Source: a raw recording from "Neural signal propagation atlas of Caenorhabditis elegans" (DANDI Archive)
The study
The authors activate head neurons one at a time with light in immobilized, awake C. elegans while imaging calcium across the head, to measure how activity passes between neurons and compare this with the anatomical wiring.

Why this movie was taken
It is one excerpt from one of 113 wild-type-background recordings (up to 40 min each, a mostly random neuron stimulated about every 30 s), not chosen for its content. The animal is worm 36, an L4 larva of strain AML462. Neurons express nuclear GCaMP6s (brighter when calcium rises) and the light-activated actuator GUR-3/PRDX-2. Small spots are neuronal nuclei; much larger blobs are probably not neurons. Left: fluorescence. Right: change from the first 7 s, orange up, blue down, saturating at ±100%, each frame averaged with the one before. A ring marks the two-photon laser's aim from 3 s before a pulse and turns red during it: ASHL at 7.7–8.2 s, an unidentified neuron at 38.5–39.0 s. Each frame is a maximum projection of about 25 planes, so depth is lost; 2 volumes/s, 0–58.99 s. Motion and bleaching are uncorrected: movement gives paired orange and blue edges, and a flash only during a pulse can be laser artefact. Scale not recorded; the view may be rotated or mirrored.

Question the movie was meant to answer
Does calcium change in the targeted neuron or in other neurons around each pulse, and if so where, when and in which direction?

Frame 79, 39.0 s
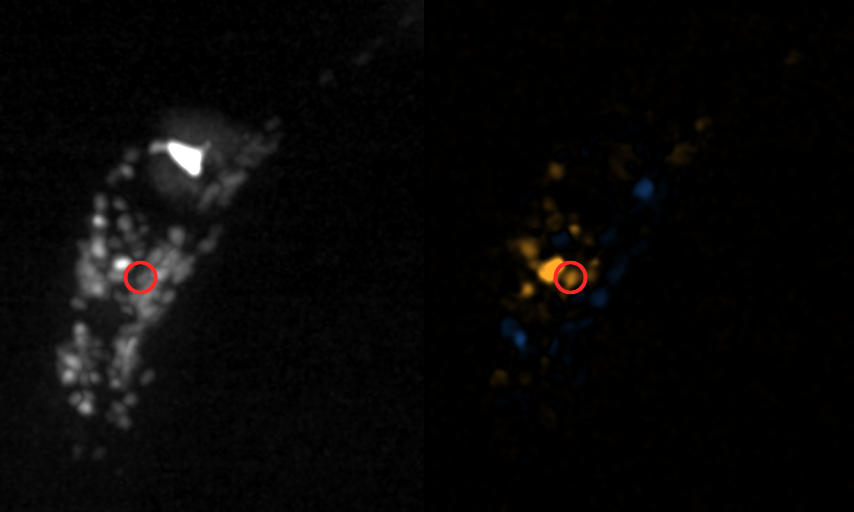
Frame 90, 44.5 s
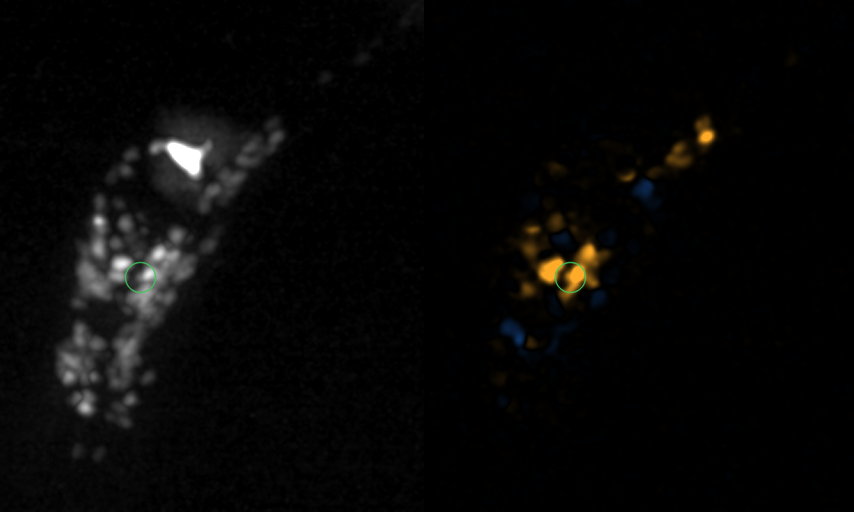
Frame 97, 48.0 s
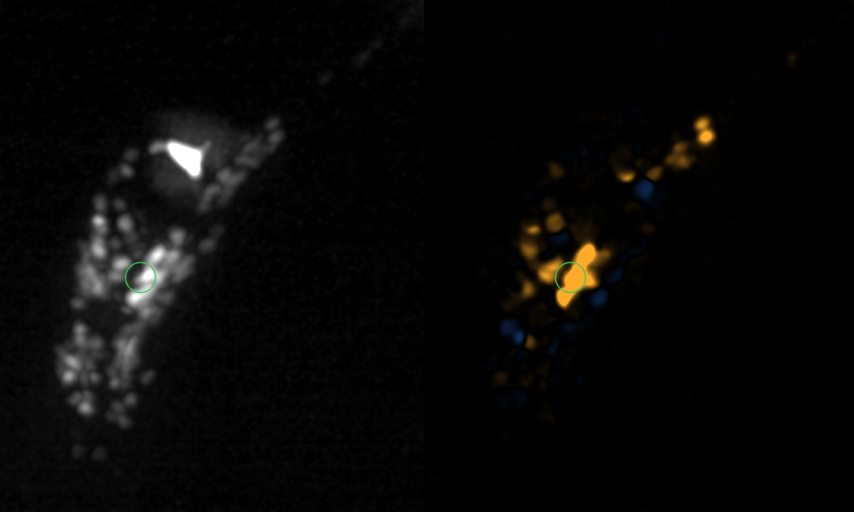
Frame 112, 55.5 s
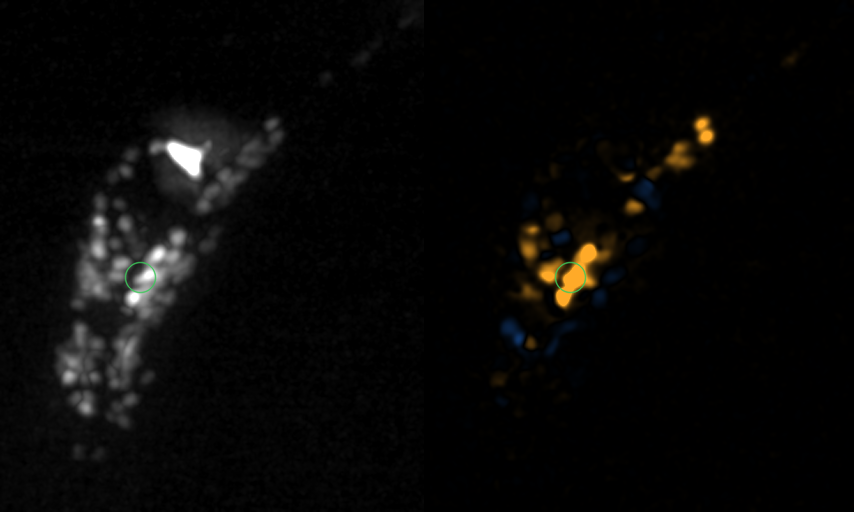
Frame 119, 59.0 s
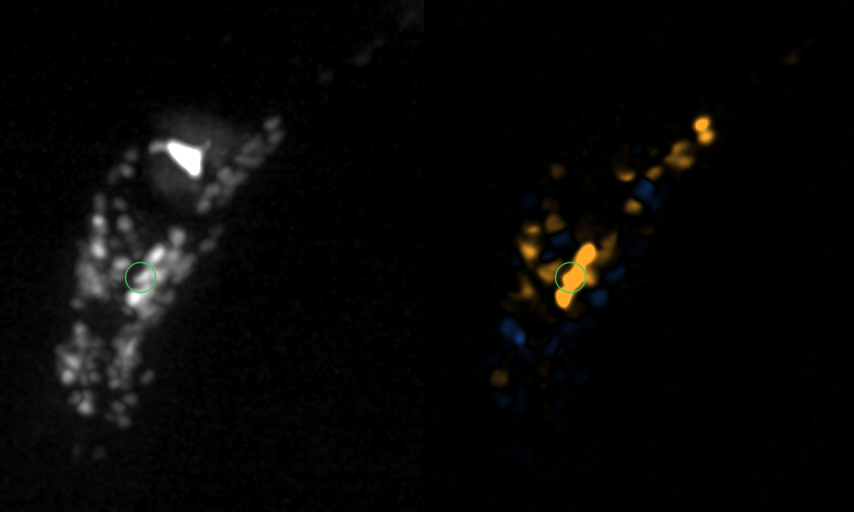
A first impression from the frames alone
Two-step response: a small local rise, then a larger rise shared with the network. Seen: after the laser flash has gone (39.5 s), the aim rises from about 40.0 s to about 1.6 times rest and holds, with its immediate neighbours quiet until 41.5 s. The aim then steps up to about five times rest by 48–50 s as its neighbours join. Inference: the first step may be direct actuator drive and the second feedback from a recruited network, which would make this a threshold-like switch into a shared state.

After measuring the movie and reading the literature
Small targeted response, then neighbours, then the aim
In one trial, a neuron hit by a laser pulse brightened slightly about a second later, several other neurons then switched on over seven seconds, and light at the target's position rose again last, although the first part of that apparent second rise came from a neighbour.

The tests that would settle this could not be run: depth-resolved traces, repeat pulses to the same cell, and mutants. Everything below concerns one pulse.

The first step is real. After the laser flash the aim was at baseline at 39.5 s and rose from 40.0 s to about twice rest, as one compact spot about 2.7 px from the ring centre. Neighbours had hardly changed. The simplest reading is the aimed cell answering the actuator, though its identity is unknown.

The next part is a neighbour. Light added at 43-45.5 s is centred 7.8 px from the first spot. Because a maximum projection can displace such a centre, I also measured the target's far flank: it gained 10.9 ± 1.9 counts in the first rise but 1.0 ± 2.1 at 43-45.5 s, while the ring-edge cell gained 84.9 ± 11.1. Approximate unmixing has the target falling slightly rather than holding.

Recruitment was staggered: a distant spot from 41.5 s, then three neighbours from about 42.0, 42.5 and 43.0 s, the last jumping again at 47.5 s. None of the five tracked spots made a comparable step in the preceding 37.5 s. This favours a link to the pulse, but one trial cannot show cause. The spread of onsets speaks against a single switch.

Against a purely ordinary account, light at the target's position did rise again. Its far flank gained 7.1 ± 1.7 counts by 45.5-47 s and a further 22.6 ± 3.5 by 47.5-50 s, and stayed up. Blur from the lower neighbour gives -2.4 to +3.6 at the same distance on its dark sides, and the jitter does not follow the ring-edge cell. So two onsets at this position are seen, about 6-7 s apart. Whether both belong to the aimed cell is not known: the later profile is broader, and depth was removed by projection. Jitter also exaggerates the sharpness at 47.5 s.

Across ten other pulses in six movies, three had an early response; all grew further, but none showed a clear hold or dip before a second rise.

The source paper is about such recruitment and names recursive paths, while treating the driven cell's trace as an autoresponse that feeds its kernels. I found no two-onset autoresponse in passages read there or elsewhere; figures and supplement were unavailable. What may be new is only the possible return of network activity to the driven cell, which the public depth-resolved recording could test.

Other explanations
1. True two-component response of the aimed cell, with network feedback as the late part (about 35%). FOR: far flank rises twice, at 40 s and about 46-47.5 s, and is flat at 43-45.5 s; late position compatible; not spill from 'low' or in step with 'right'. AGAINST: broader late profile, depth lost, 1 trial; feedback itself untested.
2. Another nucleus above or below the target produces the late rise (about 50%). FOR: crowded region, broader profile, jitter close to 'low' (r 0.86). AGAINST: centre compatible with the first spot; no separate spot resolved.
3. Threshold-like switch into a shared state (about 5-10%). FOR: activity is sustained to the end of the clip. AGAINST: onsets spread over 41.5-47.5 s; no graded stimuli, failures or repeats.
4. Later phase spontaneous and coincident (about 15%). FOR: small multi-spot steps occur before pulses in rec_16073204; one trial only. AGAINST: 0 of 5 spots made a comparable step in 0-37.5 s.
5. Laser spread to neighbours (about 5%). AGAINST: one compact early spot; neighbours lag by 2-4 s and a distant spot precedes them.
6. Movement or focus (about 5%). AGAINST: drift at most 0.1 px, lower control spot at 1.0x. FOR: six distant spots rose together at 47.5 s, but their traces mostly show recurring jitter.

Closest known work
PMC10632145 (opened), nearest: same experiment; driving one neuron activates others over all paths, including recursive ones, with variable shape. Left as new: only a possible second onset in the driven cell, in 1 trial, not attributed with certainty.
PMC11228852, TWISP (opened, selected passages): same actuator and indicator; AIYL stimulation gives large responses in AIYL, AIMR and AIML. Differs: no two-step target response in those passages.
PMC8570696 (opened, selected passages): RIM gap junctions reinforce a hyperpolarized state of the reversal circuit. Same only in the idea of circuit reinforcement; the cells here are unidentified.
PMC8139836 (not opened, abstract opening only): motor feedback to AIY sustains a motor state; a lead only.

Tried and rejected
- Drift: at most 0.1 px.
- Laser flash as the first step: aim at baseline at 39.5 s.
- One smooth rise of one nucleus: successive increases have different centres.
- Neighbour mixing as the whole second step: rejected by the late far-flank rise and the blur controls.
- Blur control limits: the ring-edge cell's surroundings are crowded, and several directions contain other rising nuclei, so only dark directions are informative.
- Free three-source fit: one source settled on the ring/UR edge, not used.
- 47.5 s as a clean global event: distant spots mostly returned at the next jitter phase.
- Linear unmixing as exact: not valid for a maximum projection with late clipping; supporting evidence only.

